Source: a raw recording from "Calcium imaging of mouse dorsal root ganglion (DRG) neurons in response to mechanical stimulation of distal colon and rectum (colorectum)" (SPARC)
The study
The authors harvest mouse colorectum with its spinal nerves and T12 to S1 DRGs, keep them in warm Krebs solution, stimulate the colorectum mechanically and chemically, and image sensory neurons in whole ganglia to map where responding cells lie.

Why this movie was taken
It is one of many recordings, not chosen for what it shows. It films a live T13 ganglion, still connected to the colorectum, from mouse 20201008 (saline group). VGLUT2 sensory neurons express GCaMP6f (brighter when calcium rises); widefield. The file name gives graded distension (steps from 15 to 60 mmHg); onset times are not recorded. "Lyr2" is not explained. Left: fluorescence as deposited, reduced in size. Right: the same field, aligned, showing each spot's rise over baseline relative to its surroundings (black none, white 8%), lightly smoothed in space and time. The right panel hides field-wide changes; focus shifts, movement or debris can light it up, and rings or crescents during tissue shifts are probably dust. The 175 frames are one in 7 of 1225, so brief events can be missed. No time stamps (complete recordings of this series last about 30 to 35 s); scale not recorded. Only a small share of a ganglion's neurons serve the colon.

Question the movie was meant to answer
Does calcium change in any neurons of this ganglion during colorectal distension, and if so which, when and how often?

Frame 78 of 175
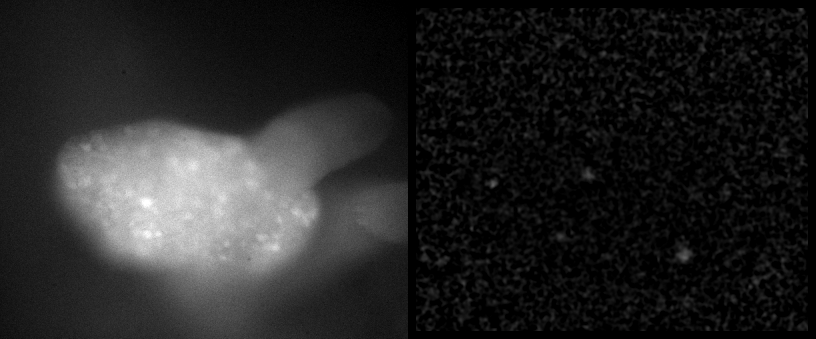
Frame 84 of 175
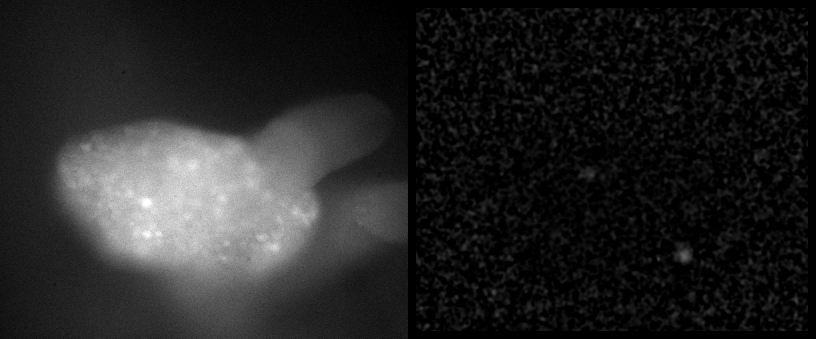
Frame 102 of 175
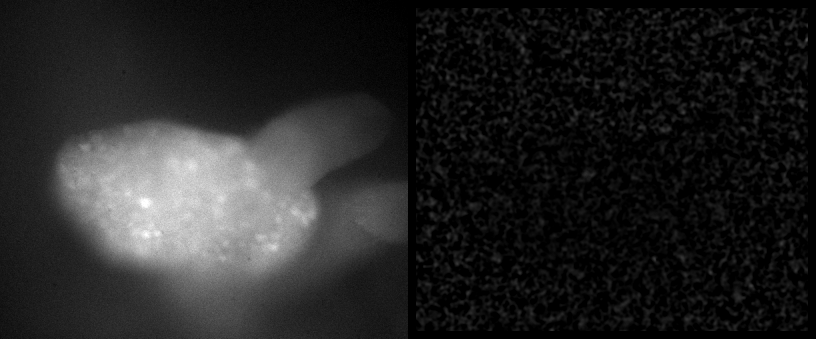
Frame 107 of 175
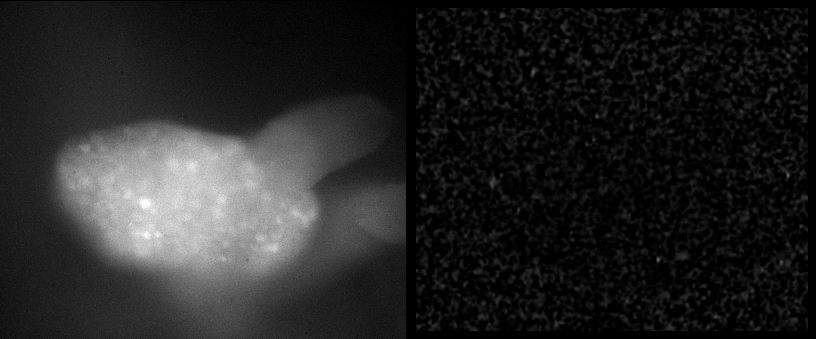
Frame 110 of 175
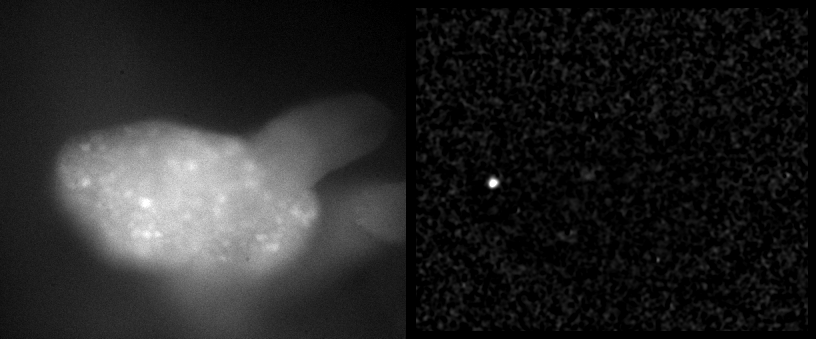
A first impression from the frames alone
A candidate high-threshold neuron appears only in the last two presumed steps and stays up longer in the later one. The same compact position rises faintly at about frames 77 to 80 and again at about 110 to 126. The ganglion's shifts, which look like step onsets, fall near 73 and 106. Both rises therefore begin about four sampled frames after a shift, with nothing resolved in the first two presumed steps. The second rise lasts several times longer. My summary said this cell shows no clear lock, but a repeated latency with recruitment only at later steps is what a graded, higher-threshold colonic afferent would show. It contrasts with the central cell, which responds to every step without growing. The signal is weak and there are only two events, so chance or a movement effect remains possible.

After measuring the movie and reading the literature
A faint neuron brightens mainly at later distensions
A faint spot in a mouse sensory ganglion really does brighten after the third and fourth presumed gut-stretch steps, but the films do not show that it ignores the earlier, gentler steps, it did not respond in two companion films, and at best it would be one more member of an already named class of stretch-sensing neuron.

The question is whether a faint cell in a T13 ganglion is a high-threshold stretch afferent, silent in the first two distension steps and recruited in the last two. Three things speak against settling this. The late-step preference is no stronger than time-shifted copies of the same trace give in 13% of cases. The response appears in 0 of 2 companion movies of the ganglion. And pressures and step onsets are not recorded, so a threshold cannot be tested.

What is seen is a real brightening after 2 of 4 presumed steps. In raw aligned fluorescence, with neighbours and a dust speck masked, the spot at (153,236) rises 2.0% at frame 79 and 3.35% at frame 115; it stays above 0.75% at 77-80 and then at 110-126. It is visible in single unsmoothed frames, without saturation or repeated frames, so averaging did not create it, although one-in-7 sampling could hide brief earlier events. In step 3 the ganglion is equally displaced at frames 76-79, 81-84 and 89-92, but only the first interval is bright (1.65, 0.28, -0.31%). In step 4 a partial optical contribution remains possible: a neighbour loses contrast and motion regression removes roughly half the rise.

The tissue shifts suggest four equal steps, as in the source paper's protocol. The cell starts 3-4 frames after shifts 3 and 4, as strong responders do in companion movies, and this locking is rare in time-shifted copies (p about 0.01, chosen after seeing the data). But responses grow as 0.65, 1.07, 1.73 and 2.33% (z 1.7, 2.8, 4.6, 6.2), so step 2 may already count, and step 3 does not clearly exceed it. A graded cell sinking into noise would look the same. It also rises 1.3% at frames 137-143, after the last step appears to end, and a spot at this site in Lyr3 is bright before any step. An equally bright in-focus response in the companions would probably have been detected (2% spot: 55-77% per step; 3%: 97-100%), though another focal plane may have hidden it.

I accept a neuron's calcium signal (85%), distension drive as slightly more likely than not (55%), and a high threshold as unproven (30%). Cause, identity and mechanism are untested. Even if right it would be ordinary: PMC7991386 defines and counts high-threshold muscular afferents with this protocol, with many colorectal neurons in T13; only this single undescribed cell would be new. Full-rate data with recorded pressure and shuffled, repeated steps at one focal plane would decide.

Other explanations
1. Irregular ongoing activity meeting steps 3 and 4 by chance. For: rises at 137-143 and ~158 outside steps; site bright before steps in Lyr3; an irregular cell in the same field (peaks 41, 91) and one active at frame 1; no repeat. Against: onset match, time-shift test for step-locking. ~30%.

2. Graded cell responding to all steps, the first below noise (low-threshold). For: +0.65, +1.07, +1.73, +2.33% and no significant late-early difference. Against: step 1 does not pass z 2. A step 2 response alone would not exclude high threshold, because the paper's class includes 30 mmHg. ~25%.

3. Movement, focus or dust. For: bright pair and dust within ~8 px; contrast of the neighbour at (157,233) falls ~10% in step 4; motion regression removes roughly half the step 4 rise; signal correlates 0.40 with sharpness. Against: equal-displacement test in step 3; sharpness changes only +0.9% and +1.9% and is flat from 110 to 126 while the signal falls; masking dust leaves it; the same regression removes much of the unmistakable left-cell response. ~10-15%, mainly for part of step 4.

4. Scattered light from the left cell: correlation 0.58, but ~85 px away, and the spot is compact. <3%.

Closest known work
Nearest: PMC7991386 (opened): same preparation, T13 included, high-threshold class defined and counted. What is left as new: only this one undescribed cell.
PMC6513768 (opened, passages): earlier method in L5-S1; 791 afferents; high-threshold muscular 18.2% of L6 and 25.8% of stretch-sensitive afferents; planes 50 um apart, which probably explains 'Lyr' (inference). Differs: no thoracolumbar ganglia.
PMC4983623 (opening of abstract only): high-threshold colonic afferents in ageing mice.
PMC6288476 (opening of abstract only): review of colorectal spinal afferents.

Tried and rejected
Displacement as the cause: rejected for step 3 by equal-displacement comparison. Dust dipole at ~162,233: separate; masking it leaves the signal. Global defocus: too small, wrong time course. Display processing: the signal is in the raw panel, in 3 single unsmoothed frames in step 3 (78-80) and 15 in step 4 (110, 112-119, 121-125 and neighbours as listed), with no saturated pixels and no repeated frames, so smoothing or projection did not create it; one-in-7 sampling can hide brief events in steps 1-2. Motion regression: unreliable because shifts coincide with steps. Repeat in companions: not found. Time-shift test on known cells: several real responders in this movie also fail it (central cell p 0.18, right cell 0.28), so with four steps it is weak; the left cell in Lyr3 passes (0.034). Step timing from two other animals: unclear, not used.

